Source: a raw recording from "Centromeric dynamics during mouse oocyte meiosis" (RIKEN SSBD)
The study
Confocal time-lapses of mouse oocytes in meiosis, on SUMO, PIAS ligases, Sgo2 and PP2A at centromeres, and on centromeric cohesion. Related recordings use Sgo2+/+ or Sgo2-/- oocytes expressing CENP-C alone or fused to PIAS1 or to its dominant-negative C350S form.

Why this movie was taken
It is one recording of the set, of an Sgo2+/+ oocyte expressing mNeonGreen-CENP-C without PIAS1, probably as a comparison for the other conditions. It was not chosen for what it shows and may be uneventful. Left panel: maximum projection of 21 planes 1.2 µm apart; green is mNeonGreen-CENP-C (targets kinetochores), magenta is H2B-mCherry (chromosomes). Depth is lost, so overlapping signals may lie at different heights. Right panel: transmitted light, middle plane only. Field 30 µm. 243 frames, about 1.81 min apart, 0 to 437.5 min; 24 frames are missing and black. The stage at the first frame is not recorded. This is one of two recordings in the session, probably consecutive parts. Whole-field jumps are probably microscope re-centring. Smoothed, gamma 0.8, fixed contrast per channel; bleaching uncorrected.

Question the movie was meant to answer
How do the chromosomes and the CENP-C signal on them behave over time in an Sgo2+/+ oocyte in meiosis?

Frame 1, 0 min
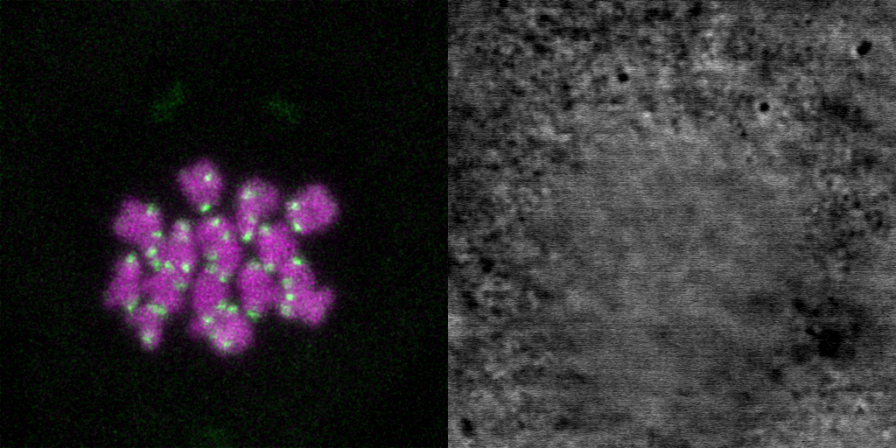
This is a mouse oocyte in the first meiotic division, the division that separates homologous chromosomes while keeping sister chromatids together. H2B-mCherry marks the chromosomes, and mNeonGreen-CENP-C marks the inner kinetochores, where spindle microtubules are anchored. Mouse chromosomes are telocentric, so each bivalent, two homologues joined by crossovers and arm cohesion, carries a sister-kinetochore pair for each homologue. In other work, separase cuts Rec8 cohesin on the arms at anaphase I, while Sgo2 recruits PP2A to the pericentromere and protects cohesin there until meiosis II. This oocyte has Sgo2 and lacks the PIAS1 fusion, so it probably shows how centromeres behave with protection intact.

The oocyte is most likely in prometaphase I. Its chromosomes are condensed and mostly separate, as stubby bodies of bivalent size, and several carry CENP-C foci at opposite ends, as expected if homologous kinetochores are being pulled apart. The bivalents spread over about 15 µm rather than forming a narrow plate, although a plate seen obliquely could look similar in projection. They lie within a smooth, granule-poor region of cytoplasm, consistent with a spindle excluding organelles. The faint, diffuse CENP-C-channel patches away from chromatin could be spindle-pole material or background; this frame cannot decide.

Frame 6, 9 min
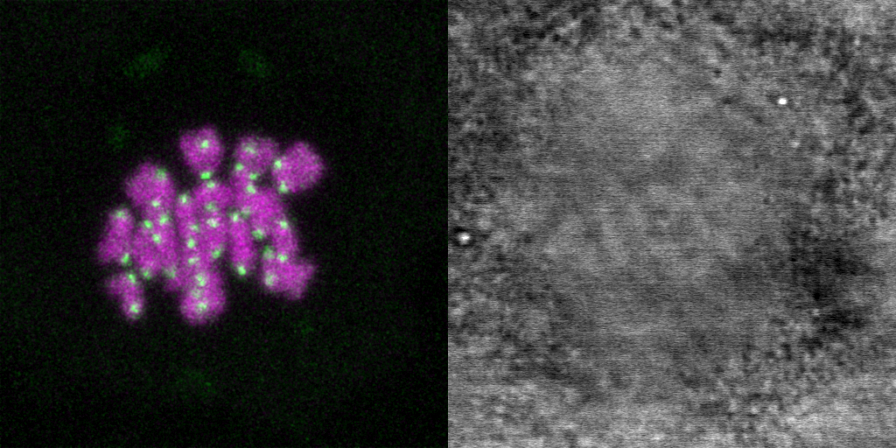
The bivalents are still being worked into place by the spindle, and prometaphase I continues. Several inner bivalents, short and variously tilted at first, become slimmer and more nearly parallel by 7-9 min, with CENP-C foci toward opposite ends. This fits microtubules pulling homologous kinetochores apart while arm cohesion and crossovers hold the homologues together. Some of the apparent lengthening could instead be bivalents rotating into the projection plane.

Alignment is incomplete. Rounder chromosomes stay at the edges, one with both foci on its inward side, and the group keeps its overall spread. Those may not yet be stably bi-oriented, but depth is lost, so their orientation is uncertain.

The faint CENP-C-channel patches now look more like pole-associated material than random background: they persist, shift with the chromosomes and lie beyond both ends of the axis along which the inner bivalents stretch. No homologues visibly separate.

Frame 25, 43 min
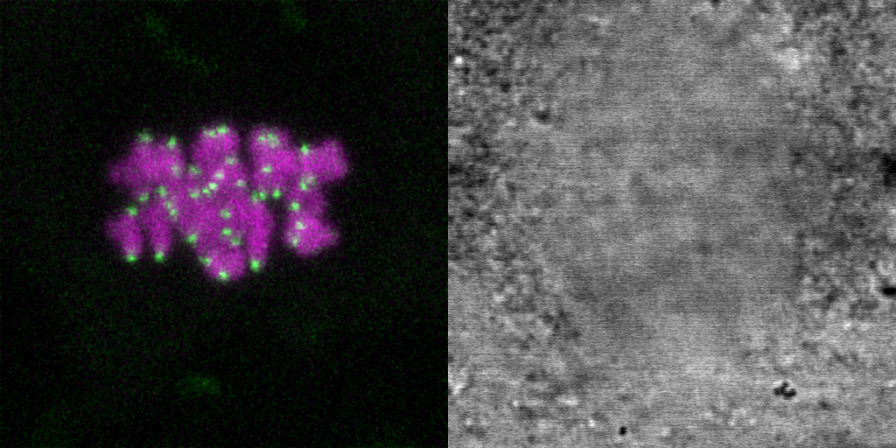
The bivalents form a shallower band as seen here, either because the spindle gathers them in late prometaphase I congression or because the spindle comes round to a less oblique view, and probably both. Along the presumed pole-to-pole axis the group shrinks from about 13 to 10.5-11 µm while staying about 16 µm wide. Most of this happens between 25 and 38 min, after the group tilts and straightens. Over the same period the polar patches move from about 22 to 24 µm apart. A spindle axis tilting into the projection plane would do both at once, and true congression with some spindle lengthening could look the same.

Many CENP-C foci now face the poles along both edges of the band, with others in its middle. Those middle foci could be the opposite ends of bivalents lying at different heights, so they need not mark misaligned kinetochores. At the side margins, some bivalents have foci spaced along the axis on their inward side and arms projecting outward, so they may be bi-oriented.

No two chromosome masses have separated, so anaphase I has not visibly begun.

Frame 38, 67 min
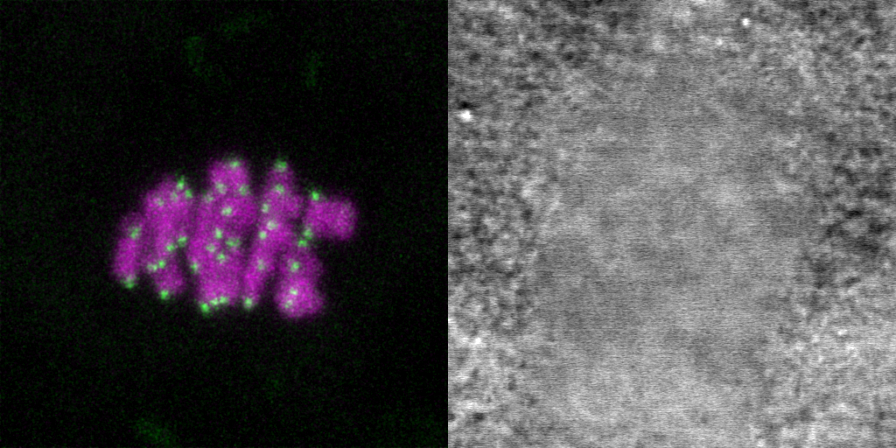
The spindle now seems to be holding the bivalents rather than gathering them further: the group stays about 16 µm wide and 11 µm deep, so the earlier compaction has levelled off. It is still more than two bivalents deep, which means congression is incomplete or the plate is seen obliquely.

The individual bivalents give better evidence of tension. The slim one at one margin keeps its two CENP-C foci about 3 µm apart along the spindle axis. At the opposite margin, a bivalent with its arms projecting outward holds its two foci 2-3 µm apart, supporting bi-orientation. One inner bivalent or its end protrudes poleward at 47-54 min, then lies closer to the group by 60 min, perhaps a kinetochore oscillation or rotation. By 67 min the inner bivalents form more parallel columns.

The polar patches drift slightly farther apart, so slow spindle elongation remains possible. No homologues separate, so arm cohesion probably still resists the pull.

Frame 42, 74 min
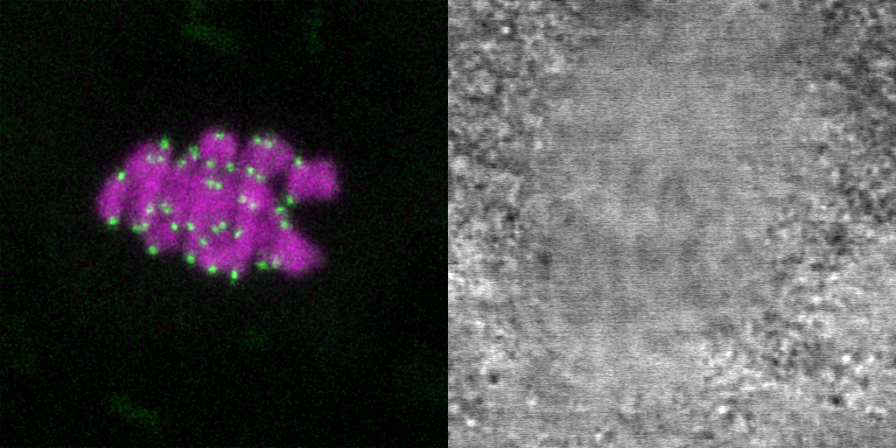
The spindle still holds the bivalents under tension rather than separating them, and prometaphase I or early metaphase I continues. The clearest change is in one margin bivalent. At 67 min its foci lay over a rounded chromatin body, but by 69 min its arms point outward, and by 74 min its two groups of CENP-C foci face inward, almost 3 µm apart along the spindle axis. It now resembles its neighbour at that margin, whose foci keep a similar spacing, so bi-orientation looks likely for both. The change could be a swing of the bivalent or rotation of the whole spindle.

Rotation is certainly part of it: the line between the polar patches and the chromosome group tilt together by a few degrees, while the patches stay about 25 µm apart, giving no support for spindle elongation here. The inner columns I described at 67 min blur together by 74 min, so their parallel order partly reflected overlap in projection. No homologues separate.

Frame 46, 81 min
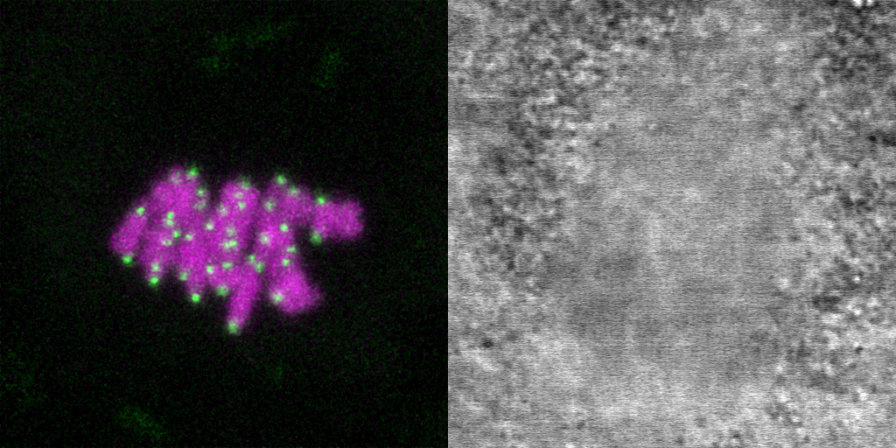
The spindle has pulled one inner bivalent out of line, so congression is still incomplete. At 76 min the inner bivalents sit in a crowded block; by 81 min one slim bivalent extends about 2 µm beyond its neighbours toward one pole. It carries CENP-C at its leading tip and probably has its other kinetochores near its inner end, about 4.5 µm away. If so, it is stretched rather than detached, and unequal or changing microtubule forces are probably shifting it poleward.

Spindle rotation contributes too. Several bivalents on the opposite side, rounded at 74-76 min as if seen nearly end-on, now look elongated and parallel, which would also expose a bivalent previously hidden by overlap. The margin bivalents keep inter-kinetochore spacings of roughly 2-3.5 µm, suggesting steady tension.

The polar patches remain about 25-26 µm apart and no homologues separate, so one protruding bivalent is no evidence of anaphase.

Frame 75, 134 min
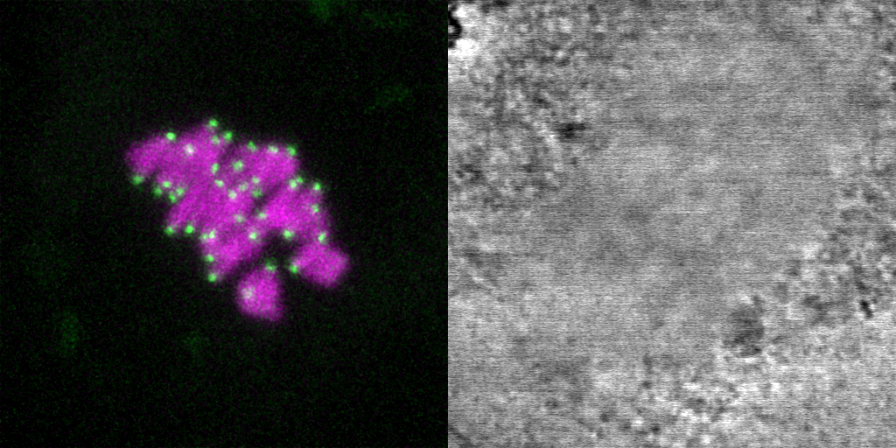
The spindle is turning as a unit while its bivalents still shuttle along it, so the oocyte remains in late prometaphase or metaphase I. The line between the polar patches swings by about 25°, mostly after 108 min. The chromosome group and the granule-poor zone swing with it, so the organelle-excluding spindle region turns too, perhaps through actin forces or drift of the whole oocyte.

The bivalent protruding at 81 min is back in line by about 92 min, so that excursion was transient. At 107 min another bivalent briefly tapers toward the opposite pole, with CENP-C at its tip. At 123-125 min a slim bivalent, perhaps the one from 81 min, extends toward the first pole, with CENP-C at its tip and probably its partner kinetochores about 5 µm behind; by 134 min none protrudes. Unequal, fluctuating microtubule pull on still-linked bivalents would explain this.

By 134 min many CENP-C foci line both pole-facing edges. The group is again 10-10.5 µm deep, as it was before the excursions, so alignment is restored but not clearly improved. Two margin bivalents keep foci 2-3 µm apart along the turned axis. The polar patches lie only 1-2 µm farther apart, and no homologues separate.

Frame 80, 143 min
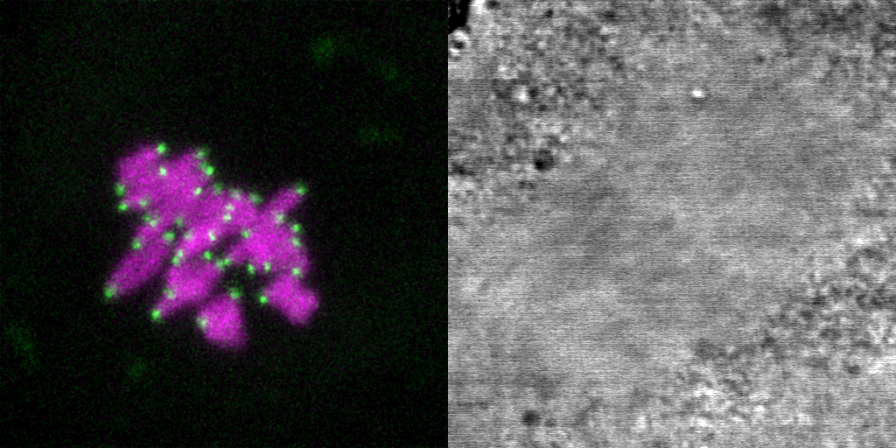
The spindle now pulls several bivalents out of line toward both poles, something not seen earlier, when one protruded at a time. From 134 to 139 min they form fairly orderly parallel columns; the change comes abruptly at 141-143 min. One slim chromatin body then advances almost 3 µm toward one pole relative to a margin bivalent, with CENP-C at its tip. A neighbour becomes pointed in the same direction, and a third extends toward the opposite pole. The extremes of the group spread from about 10 to 14 µm along the axis.

This could be larger kinetochore oscillations under unequal microtubule pull, or the first loss of arm cohesion at anaphase I. The longest body has CENP-C near both ends, about 5 µm apart, which favours a stretched, still-linked bivalent. One margin bivalent keeps its foci 2-3 µm apart, and two chromosome masses have not formed, so anaphase is unproven. Spindle rotation slows, and the polar patches stay about 27 µm apart, so the spreading comes without spindle elongation.

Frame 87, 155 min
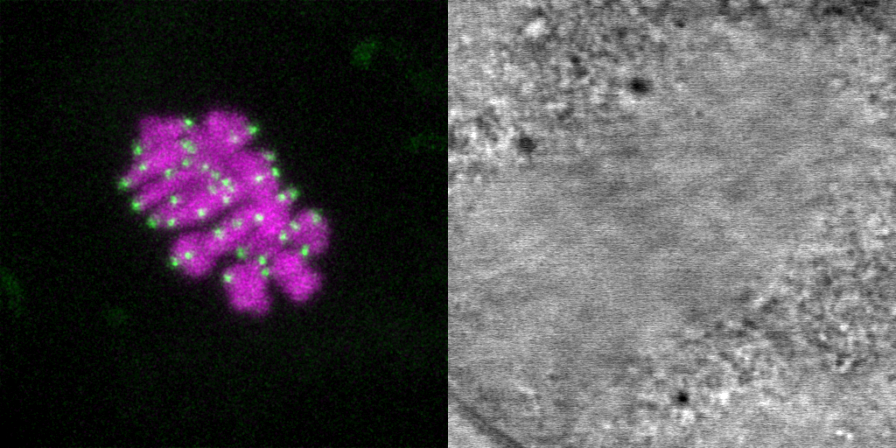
The spindle draws the straggling bivalents back into the plate, so the spreading at 143 min was a reversible excursion and not the start of anaphase I. By 146 min the bivalent that had advanced toward one pole is nearly flush with its neighbours. Those extending toward the other pole shorten by 152 min, and the group's depth falls from 13-14 to about 10 µm while it stays about 16 µm wide. Once homologues have lost cohesion they would not be expected to reunite, so the linkages probably held while kinetochore forces rebalanced, though rotation alters the apparent lengths.

By 155 min most inner bivalents again lie in parallel columns along the spindle axis. One margin bivalent keeps its foci about 2.5-3 µm apart, consistent with bi-orientation under tension. Another, rounded, has emerged at that margin.

The spindle axis turns roughly another 10° without clear lengthening. A curved boundary, probably the oocyte surface, enters view beyond one pole; drift or re-centring could explain this, so spindle migration is unproven.

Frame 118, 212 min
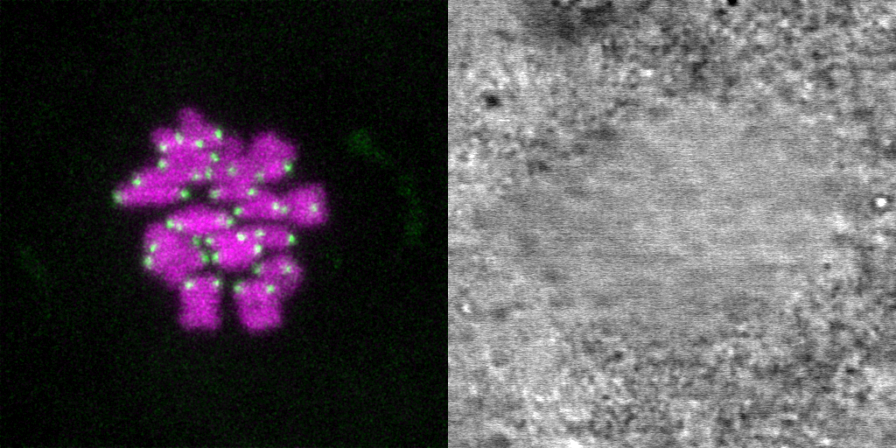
The spindle keeps the oocyte in late prometaphase or metaphase I, still turning while individual bivalents are tugged along it. The pole line and chromosome columns swing another 20° or so. The polar patches also come closer together in projection, from about 27 to 24 µm, so the spindle axis is probably tilting out of the projection plane as well, although some real shortening is possible.

From 165 min the bivalents resolve into two staggered tiers, and the group reaches about 14 µm deep by 212 min. The tiers do not look like separating homologues, because many bodies in each tier carry CENP-C at both ends, and the poles approach each other instead of parting. A tilted plate, with its near and far rims offset in projection, fits better.

One slim bivalent extends poleward at 163-174 min, but none stands out at 184 min. A slim bivalent, perhaps the same one, then protrudes 2-3 µm at 193-204 min and still leads at 212 min, with probable partner kinetochores about 4.5-5 µm behind. Two margin bivalents keep foci roughly 2-3 µm apart, so linkage under tension persists. Unequal pulling may delay anaphase, but checkpoint activity is not visible.

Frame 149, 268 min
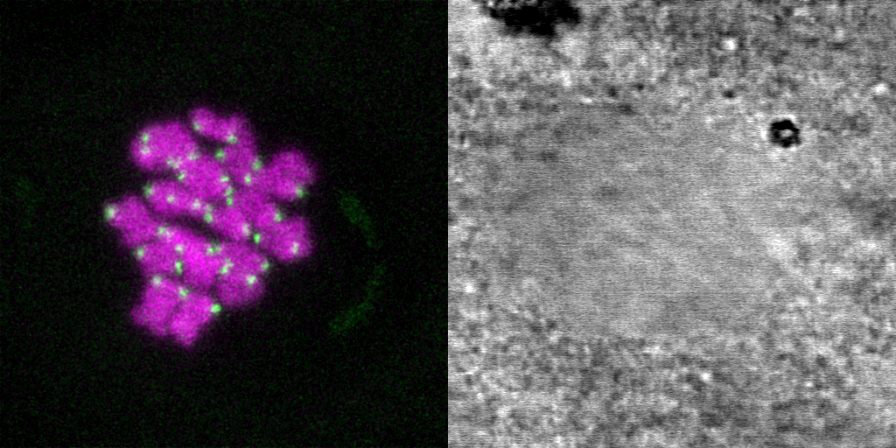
The spindle still holds linked homologues in late prometaphase or metaphase I and keeps turning, now visibly in depth as well: the pole line and bivalent columns swing another 20-25°, while the polar patches come as close as 21 µm at 228-239 min and move back to 23-24 µm by 268 min. The group is deepest, about 15 µm, when the patches are closest. A spindle axis tilting out of the projection plane and part of the way back explains both; a real shortening of the spindle is less likely but not excluded.

The bivalent protruding at 212 min falls back in line by 221-230 min, its presumed kinetochore spacing shrinking from about 4.5 to 3.5 µm. Margin bivalents shorten too, from about 2 to 1.5 µm between foci, so tilting accounts for much of this and relaxing microtubule pull need not be invoked, although it may contribute.

Rounded bivalents then occupy both pole-facing edges, several with CENP-C groups about 2 µm apart, one over the body and one inward. They resemble bivalents seen more nearly end-on, so the depth need not mean poor congression.

The two bivalents at one side margin meet, part and meet again, suggesting small shifts along the axis. At 221-230 min, one may have a chromatin-poor centre, possibly a ring bivalent joined by more than one crossover. Anaphase I has not begun.

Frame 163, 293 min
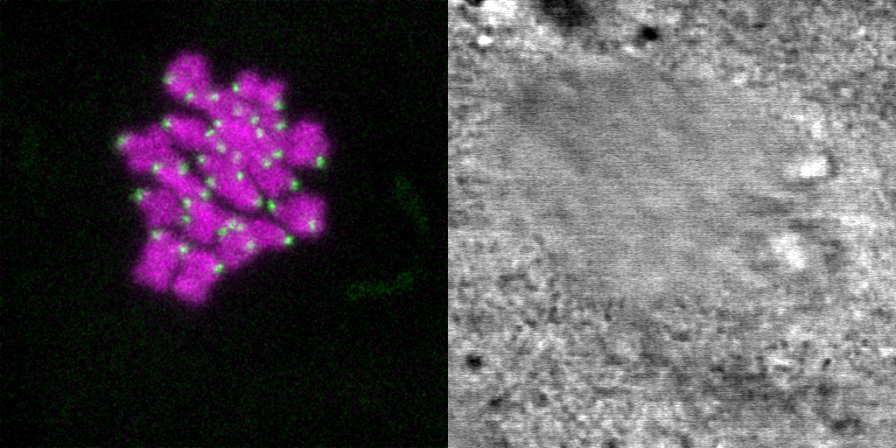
The spindle holds its bivalents under a pull that still fluctuates, and late prometaphase or metaphase I continues. A rounded bivalent at one pole-facing edge moves 1-2 µm beyond its neighbour between 271 and 280 min, is nearly flush by 284, stands out again at 289 and is back by 293 min. These reversals suggest changing microtubule force on a linked pair, with some apparent motion from rocking of the group. By 293 min another bivalent tapers toward the same pole, with CENP-C at its tip and probable partner kinetochores 3-4 µm behind, as if stretched.

At 284 min several inner bivalents lie parallel with CENP-C near both ends, good evidence of bi-orientation, though foci from bivalents at other heights may overlap them. The two margin bivalents keep foci about 2 µm apart.

The pole line turns only a few degrees, so the earlier swing has slowed, while the polar patches move from about 23.5 to 25.5 µm apart, as if the spindle axis were tilting back toward the projection plane. One polar patch forms a broad, two-part arc, consistent with an acentriolar pole made of several microtubule-organizing centres, though its identity is unconfirmed. No homologues separate.

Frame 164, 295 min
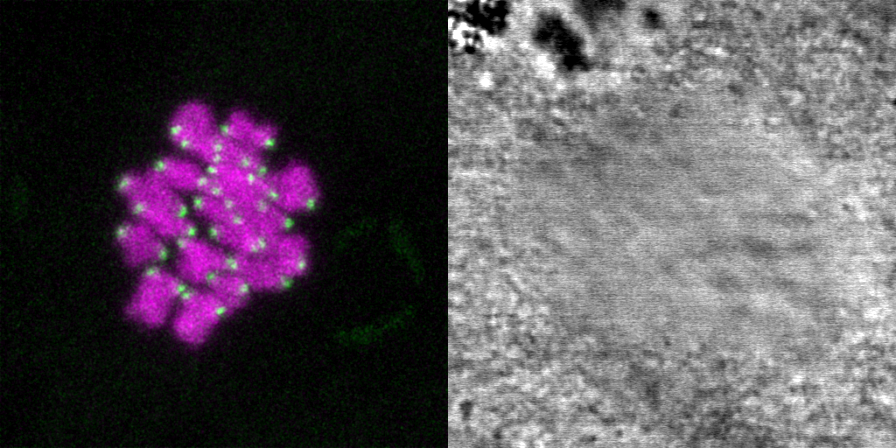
The spindle holds its linked bivalents at the same overall stretch, so late prometaphase or metaphase I continues. The whole scene shifts about 3 µm together, and the vesicles near one pole leave the transmitted-light plane, so this is probably re-centring or drift and not spindle migration.

At one side margin, a CENP-C focus that the two neighbouring bivalents seemed to share resolves into two, about 0.5 µm apart. Each bivalent now has its own pair, 2-2.5 µm apart along the spindle axis, which strengthens the case that both are bi-oriented. Inside the group, a gap opens between the two tiers, lined on both sides by CENP-C foci. The bodies beside it still carry CENP-C toward their outer ends as well, and the group has not deepened, so small shifts of tilted, intact bivalents fit better than homologue separation.

One polar patch now shows a third, inner segment, making it ring-like. That supports a multipart acentriolar pole, although a changed stack height could have exposed it.

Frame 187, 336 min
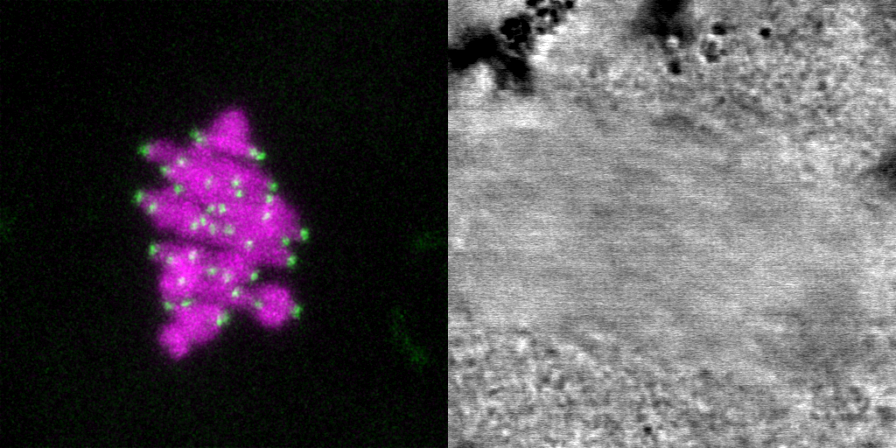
The spindle still holds linked homologues in metaphase I, or late prometaphase, and their kinetochores now lie farther apart in projection. Two margin bivalents with arms pointing outward carry CENP-C groups about 3.5-4 µm apart along the spindle axis by 336 min, against about 2-2.5 µm for the margin pair at 295 min, while the group shrinks from roughly 14 to 12 µm deep. The pole line turns back by about 5°, and the polar patches move from about 25.5 to 28 µm apart. All of this fits the axis tilting into the projection plane and exposing the plate more edge-on; real spindle lengthening with higher tension is possible too.

Uneven pulling continues. A slim bivalent stretches poleward at 309-320 min, draws back at 322 min and leads again at 324-327 min, while a cleft opens beside it and closes by about 331 min. Another bivalent sits apart at the opposite edge from 315 min, still bearing CENP-C on both sides, so it looks displaced but intact. Arm cohesion apparently holds, and anaphase I has not begun.

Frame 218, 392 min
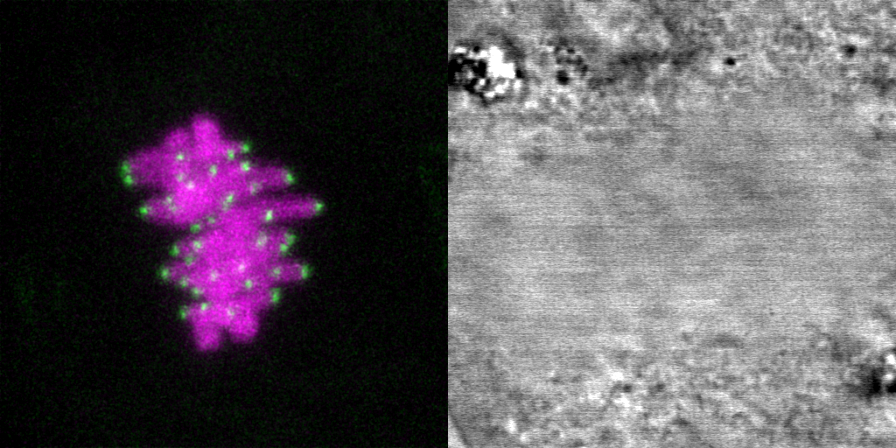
The spindle pulls one stray bivalent back and displaces others, so linked homologues still shuttle in late prometaphase or metaphase I. The bivalent standing apart at 336-345 min, with CENP-C on both sides about 3.3 µm apart, has rejoined the group by 354 min. This supports my reading that it was displaced but intact.

A slim bivalent then extends toward the opposite pole at 354-367 min and no longer stands out at 374 min. From 374 min several bivalents taper poleward on the other side; by 392 min one leads by about 2 µm, with CENP-C at its tip and a possible partner focus 3.4 µm behind. Uneven microtubule pull on bivalents held by arm cohesion probably explains these alternating excursions.

The group's overall depth swings between about 11 and 13.5 µm, but only as single bivalents protrude. The bulk of the plate stays about as shallow as at 336 min, so the other bivalents keep their alignment. The pole line continues to turn back, by another 20-25°, while the faint polar patches remain 26-29 µm apart. Two chromosome masses do not form, so anaphase I has not begun.

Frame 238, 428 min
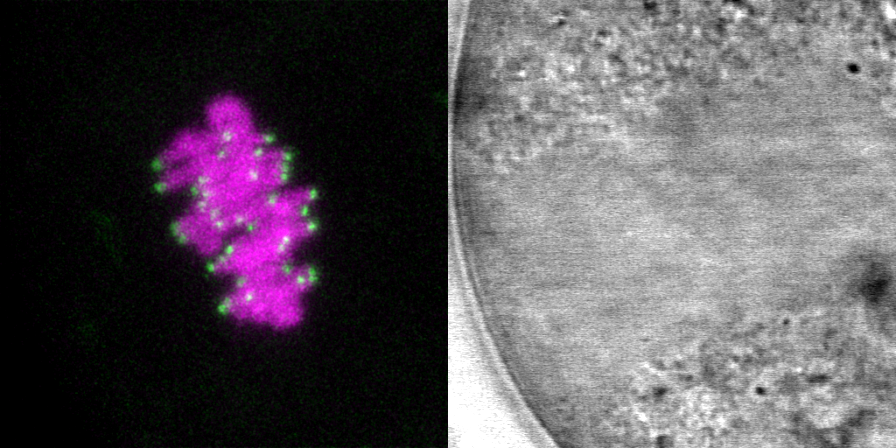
The spindle draws its stretched bivalents back into a tighter plate and probably moves toward the oocyte surface, while metaphase I, or late prometaphase, continues. The bivalent leading at 392 min is nearly flush by 400 min. At the opposite edge, a bivalent stands out from about 400 to 418 min, with CENP-C at its tip and possible partner foci about 4 µm inward, and falls nearer its neighbours by 423-428 min. Along the pole axis, the group shrinks from about 12 to 9-10 µm by 400 min and stays there. A more edge-on view does not explain this well, because the polar patches stay near 28 µm apart until 412 min and then draw in to about 25 µm, the opposite of what such a view would give; better alignment is more likely, though earlier shallowing reversed.

The oocyte surface comes 2-3 µm closer to the chromosomes, gradually after about 400 min, and the granule-poor zone now reaches it, one pole leading. Re-centring cannot change that distance, so this is the first real support for migration, which in other mouse oocytes is actin-driven (PMC6959240); oocyte rolling or refocusing remains possible. The pole line turns about 10° and then partly back, without elongation, and no homologues separate.

